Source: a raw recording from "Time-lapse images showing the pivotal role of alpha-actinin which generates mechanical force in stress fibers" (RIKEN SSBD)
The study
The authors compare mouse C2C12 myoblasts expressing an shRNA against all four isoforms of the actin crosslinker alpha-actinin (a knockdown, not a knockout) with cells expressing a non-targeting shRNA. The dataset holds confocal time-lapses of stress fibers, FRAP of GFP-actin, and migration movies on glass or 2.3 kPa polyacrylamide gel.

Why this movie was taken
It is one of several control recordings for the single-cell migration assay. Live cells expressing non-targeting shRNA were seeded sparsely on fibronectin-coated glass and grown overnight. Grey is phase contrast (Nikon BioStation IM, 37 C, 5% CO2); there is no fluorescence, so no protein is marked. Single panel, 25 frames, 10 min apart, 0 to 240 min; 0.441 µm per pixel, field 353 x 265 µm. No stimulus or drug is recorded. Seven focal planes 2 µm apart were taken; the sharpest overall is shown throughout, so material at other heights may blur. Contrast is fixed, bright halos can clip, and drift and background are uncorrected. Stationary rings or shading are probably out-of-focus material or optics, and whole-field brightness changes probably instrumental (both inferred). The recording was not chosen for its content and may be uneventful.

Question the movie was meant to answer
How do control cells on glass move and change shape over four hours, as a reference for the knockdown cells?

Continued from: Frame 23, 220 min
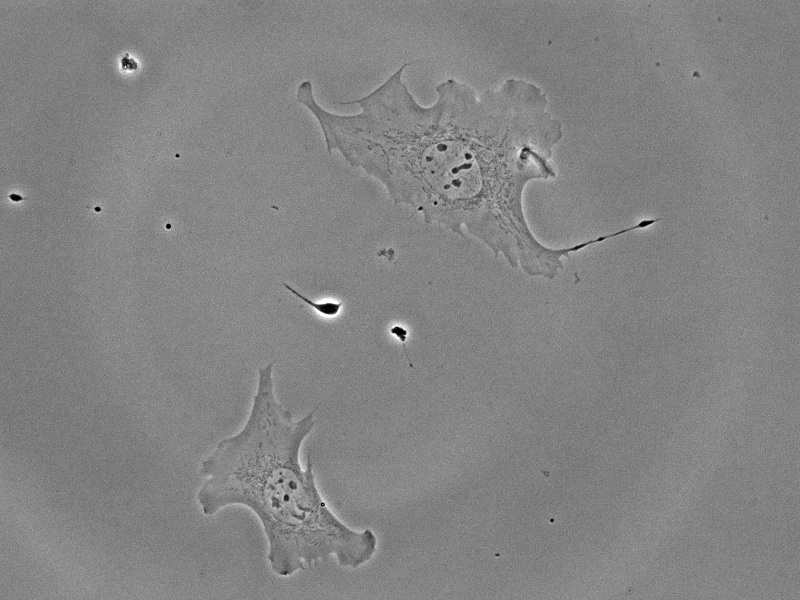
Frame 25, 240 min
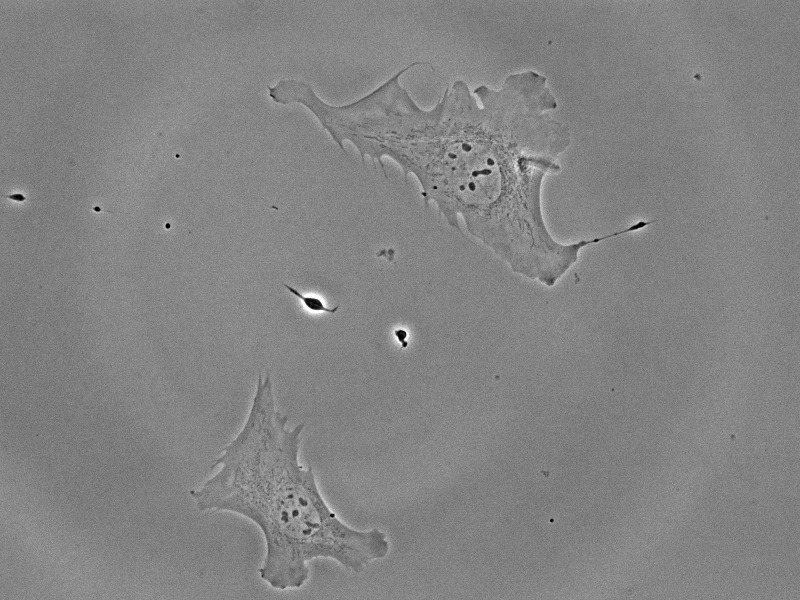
The daughters are still drifting apart, and both now look more like crawling cells with a pulled-in rear. Their nuclei separated by about another 8 µm. The lower daughter's nucleus moved roughly 8 µm away from her sister. The spikes facing that sister, which had held, drew in about 5–8 µm, probably as adhesions yielded to contraction, while her two leading lobes gained 5–6 µm.

The upper daughter's nucleus moved about 9 µm toward the tail side, and her rear margin retracted into scalloped arcs between spikes. Yet her opposite arm lengthened about 13 µm, so protrusion remains split between two ends. Lamella advanced over the tail's base as its end bead slipped only 3–4 µm. The persistent fold-like object favours captured debris over a ruffle.

The fragment's bead slid about 6 µm between nearly fixed ends, suggesting cytoplasmic flow through an anchored remnant. The neighbouring shed clump reeled in its thread, consistent with membrane or cortical tension.

This baseline therefore includes a division, limiting its use as ordinary migration.

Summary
A myoblast on fibronectin spreads by pushing out actin-driven lamellae, gripping through adhesions and contracting behind them. This control cell did so only briefly before dividing. From 0 to 30 min it tested several lobes while trailing a long anchored tail; by 30 min its nuclear outline and nucleoli were already fading. By 40 min it had condensed its chromosomes and lost about a third of its spread area, and it held a metaphase plate at 50–60 min. It never fully rounded: three processes stayed attached. Anaphase and cleavage fell between 60 and 70 min. Both daughters then respread in opposite directions, probably as falling Cdk1 activity let adhesions and branched actin rebuild; the upper daughter's front gained about 20 µm in 10 min by 80 min. Their crawling stretched the bridge from 90 min. Clear nuclei with nucleoli had re-formed by 120 min, and no connection between the sisters was visible from 130 min. That break was in the lower daughter's stretched tail, beyond the midbody candidate; the upper daughter stayed tied to the abandoned piece until about 180 min. Meanwhile protrusions competed, collapsed and reopened while rears retracted in steps. By 240 min the nuclei lay roughly 170 µm apart.

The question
Partly. The frames from 130 to 240 min best show interphase movement: thin, well-spread, multipolar control cells with scalloped margins, persistent tails and repeated protrusion and collapse, although the upper daughter still dragged a tether until about 180 min. Between 170 and 240 min each daughter's nucleus moved roughly 23–28 µm net, about 20–24 µm per hour, without one lasting front. The 0–30 min frames show similar shape changes, but mitotic withdrawal may already have begun. Frames from 40 to 120 min show rounding, respreading and tethered separation, so they should not count as ordinary migration. Two other control recordings from this set show no division, yet similar competing lobes and long beaded tails, so those traits are not peculiar to fresh daughters. Two sisters from one division cannot define a population baseline, and without knockdown cells this movie says nothing about alpha-actinin's effect.

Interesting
1. Three processes survived mitosis, and one daughter respread along the old arm and stayed more widely spread at 240 min, covering roughly 1.8 times her sister's area. Retraction fibres carry a memory of the mother's shape in other cells (PMC7614879); here they may have biased unequal respreading. The persistence is clear; the causal role is a guess, since unequal division would also fit. Micropatterned fibronectin or laser-cutting one process in metaphase, with paxillin and spindle markers, would test it.

2. The lower daughter's old process stayed tethered to her sister, then was left behind as a fragment whose bead still moved 50 min later. It could be an anucleate remnant with an active cortex. Detachment is fairly certain; activity is uncertain, since passive tension could move the bead. DNA, membrane and actin labels with myosin inhibition would help.

3. The small dark bead on the bridge stayed on the upper daughter's tether, was reeled in with her rear and lay at her margin once that tether broke. It could be the midbody, kept by the upper daughter, with separation completed on its far side well after the sisters had parted; confidence is moderate for the path and low for the identity. A second dark granule rode on the lower daughter and is not that bead. Fluorescent MKLP1 or CEP55 and faster imaging would decide.

